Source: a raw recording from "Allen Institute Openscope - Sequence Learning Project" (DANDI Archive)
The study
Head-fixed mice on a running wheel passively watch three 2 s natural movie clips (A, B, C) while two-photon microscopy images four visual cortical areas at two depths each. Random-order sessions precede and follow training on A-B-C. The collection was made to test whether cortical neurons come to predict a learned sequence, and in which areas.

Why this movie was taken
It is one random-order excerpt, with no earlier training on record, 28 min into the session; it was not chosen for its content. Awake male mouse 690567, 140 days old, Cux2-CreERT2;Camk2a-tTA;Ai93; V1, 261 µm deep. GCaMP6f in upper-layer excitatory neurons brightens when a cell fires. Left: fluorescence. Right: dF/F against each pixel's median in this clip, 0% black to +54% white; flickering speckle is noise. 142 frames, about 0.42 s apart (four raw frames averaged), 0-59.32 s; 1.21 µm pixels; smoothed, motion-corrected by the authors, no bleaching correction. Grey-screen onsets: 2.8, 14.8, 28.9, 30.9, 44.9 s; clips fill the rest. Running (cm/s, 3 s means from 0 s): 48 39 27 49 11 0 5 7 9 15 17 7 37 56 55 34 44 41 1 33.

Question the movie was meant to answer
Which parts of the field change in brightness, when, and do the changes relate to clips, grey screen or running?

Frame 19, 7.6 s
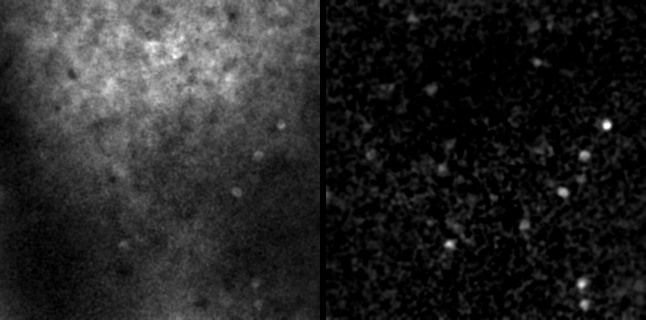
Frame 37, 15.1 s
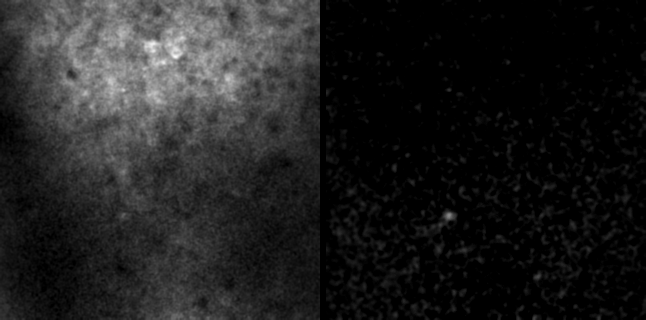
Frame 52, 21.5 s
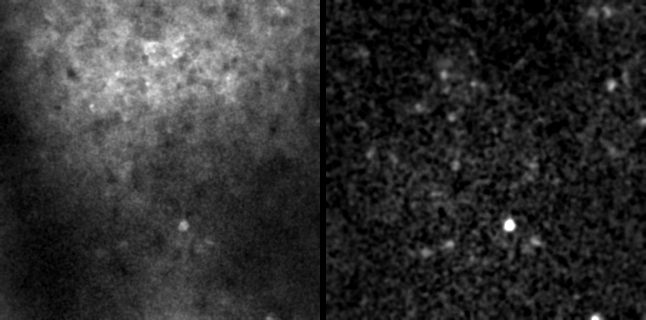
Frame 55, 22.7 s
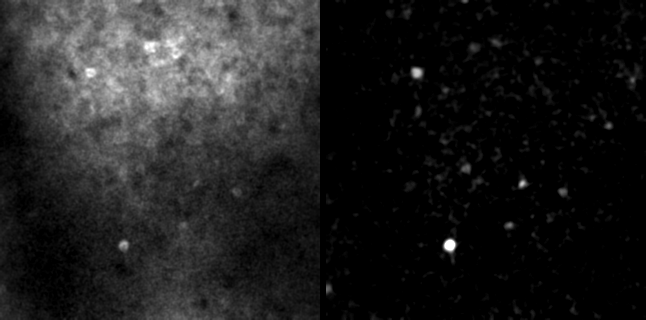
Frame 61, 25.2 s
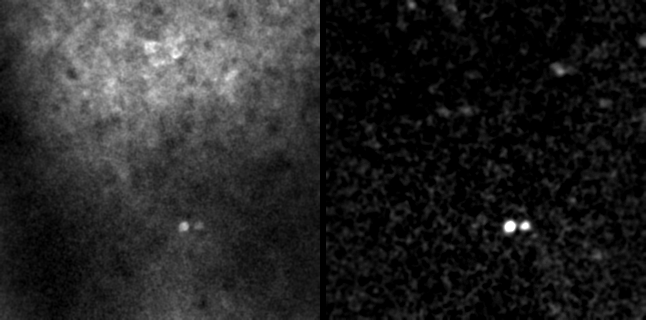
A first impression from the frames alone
A neuron silent in most clips fires late in grey, and apparently twice during the doubled grey. In the frames and notes, this spot exceeds the dF/F ceiling late in grey at 4.6, 30.3 and 46.7 s, starting about 1.3-1.8 s after the clips stop. In the double grey (onsets 28.9 and 30.9 s) it is strong at 30.3, weak at 31.6, recovering at 32.0, past the ceiling at 32.8 and still strong at 33.7 s. The two peaks are thus about 2 s apart although nothing changed on the screen between the two grey slots. Known: every item lasts 2 s, so by 28 min the cadence is well practised even though clip order is random. Inference: the cell may track elapsed time or anticipate the next transition, rather than simply respond to grey. Alternatives are a slow OFF or rebound response, bursty spontaneous firing, or running-gated luminance tuning, since it was silent in the one grey period with the mouse still. The spot is compact, so it could be a dendrite of a deeper Cux2-positive cell cut in cross-section.

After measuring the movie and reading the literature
One V1 cell fires only late in grey
In this one-minute recording one small spot in mouse visual cortex began to light up in four of five grey-screen slots, each time just over a second in, and clearly in none of the 26 movie-clip slots, but a single double burst in one four-second grey cannot show that the cell was keeping time.

What cannot be tested comes first. The claim that this cell times two seconds needs many double greys, the display signal, pupil and fine running. This excerpt offers one double grey, so that claim stays open and unlikely.

What is seen: one spot of 149 begins to brighten in 4 of 5 grey slots (3 of 4 grey runs) and in none of 26 clip slots at the working threshold. It starts 1.05-1.37 s into each slot and is silent in the 14.8 s grey. The double grey holds two bursts, separated for every decay constant tried. No circular shift of 132 gave any spot this selective, and one of 300 label shuffles did, though the criterion followed the sighting.

What went against it: at a lenient threshold the spot also scores one clip slot. The steepest part of two bursts lies in frames that may straddle the return of clip C. Starting in grey is firm; firing only in grey is not, within a frame.

Could processing have produced it? Averaging four raw frames blurs latency by up to 0.42 s and can merge spikes, but cannot create two bursts or select grey. The clip-median baseline hides tonic firing, and the display ceiling hides peak size. Shrinking and smoothing set part of the 6.7 µm width. This is a single imaging plane, not a projection; light from above or below, or crosstalk from a paired plane, could misplace the cell. The one-minute excerpt is the main risk, since it fixes which clip and speed go with each grey. Motion, repeated frames and neighbour leakage are excluded.

Cause is untested. The second burst would match the first latency by chance in one sixth to one third of cases. Two other spots were active in the same double grey only, one with two bumps, suggesting a state change; yet no other spot had an event at the first burst. The silent grey was both the only still one and the only one after clip B. These cannot be separated. An AM cell of the same mouse prefers grey in 5 of 11 slots, with no burst in a triple grey, but it is another cell. No other random-order movie of three has a match.

Nearest opened paper: PMC10849505 describes early and ramping grey-period cells in untrained V1. PMC12094227 attributes omission ramping mainly to OFF responses. What remains new is one longer-latency cell and one double burst. I conclude: a real, unusually selective, delayed grey-preferring cell, a new case of a known kind. The whole session, split by preceding clip, running and grey-run length, would decide.

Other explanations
1) Learned 2 s interval or anticipation. For: same latency in the second slot (1.18 s), onsets about 2.1 s apart, 1 of 1 double grey. Against: n=1; about 6 eligible frames, so landing within a frame by chance is about 1/6 to 1/3; 0 of 26 clip slots although the cadence continues there; silent in 1 of 5 greys; the AM grey cell shows 0 bursts in a triple grey (a different cell). About 9%. 
2) Response to the grey slot being presented again (redraw, blank, luminance step at 30.9 s). For: same latency. Against: no clear second dip in field brightness. Not testable, display signal absent. About 9%. 
3) After-response specific to clip C: 3 of 3 greys directly after C fired, 0 of 1 after B; C followed by another clip gave 0 onsets of 10. Against: 1 of 4 bursts followed grey. Confounded with running: the silent run is also the only still one (0 cm/s; 15-39 in the others), and either match has probability 1/4 by chance. About 11%, may be part of the best explanation. 
4) Chance: four random slots all grey has P=1.6e-4 for one cell; field-wide 1 of 300 permutations, 0 of 132 shifts; slot 30.9 is not independent of 28.9. About 4%. 
5) Artefact: about 2%, see full report. 
Dendrite or small/out-of-focus soma: undecided.

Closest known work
Nearest: PMC10849505 (opened as passages): mouse V1 L2/3 two-photon; in 800 ms grey between sequences some cells are active about 300 ms after grey onset and others ramp to the end, already before training, which the authors think unlikely to be learned. Same: timed grey firing without training. Left as new: only the longer latency (over 1 s) in one cell and one double burst in consecutive grey. 
PMC12094227 (opened as passages): visual cortex cells ramp through omissions without locking to the missing image, best explained by OFF responses and possibly temporal expectation. Differs: trained task, 250 ms images, electrophysiology. 
PMC4537103 (opened as passages): late rebound responses of V1 L2/3 cells after brief grating flashes. Differs: not continuous grey after movies.

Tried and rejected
Second cell as selective in this field: 0 of 149 spots; 0 others even at 3 grey slots and no clip slot. (42,155) has late-grey onsets at 32.4 and 46.3 s but also fires in clip C at 19.4 s and is noisy. Field-wide echo of the second grey slot: other spots with events are 0 at 30.3 s, 3-4 at 30.7-31.1, 1 at 31.6 s, too few. Motion, duplicates, neighbour leakage: negative. Lenient threshold 3: went against strict selectivity. Training-movie alignment: field correlation 0.66 against 0.87 between halves of this movie; 32% of active spots land on active places against 2-14% when shifted, so single-cell identity is weak. AM detection split cells: 38 spots are at most 21 after merging, so its event counts are not cell counts.

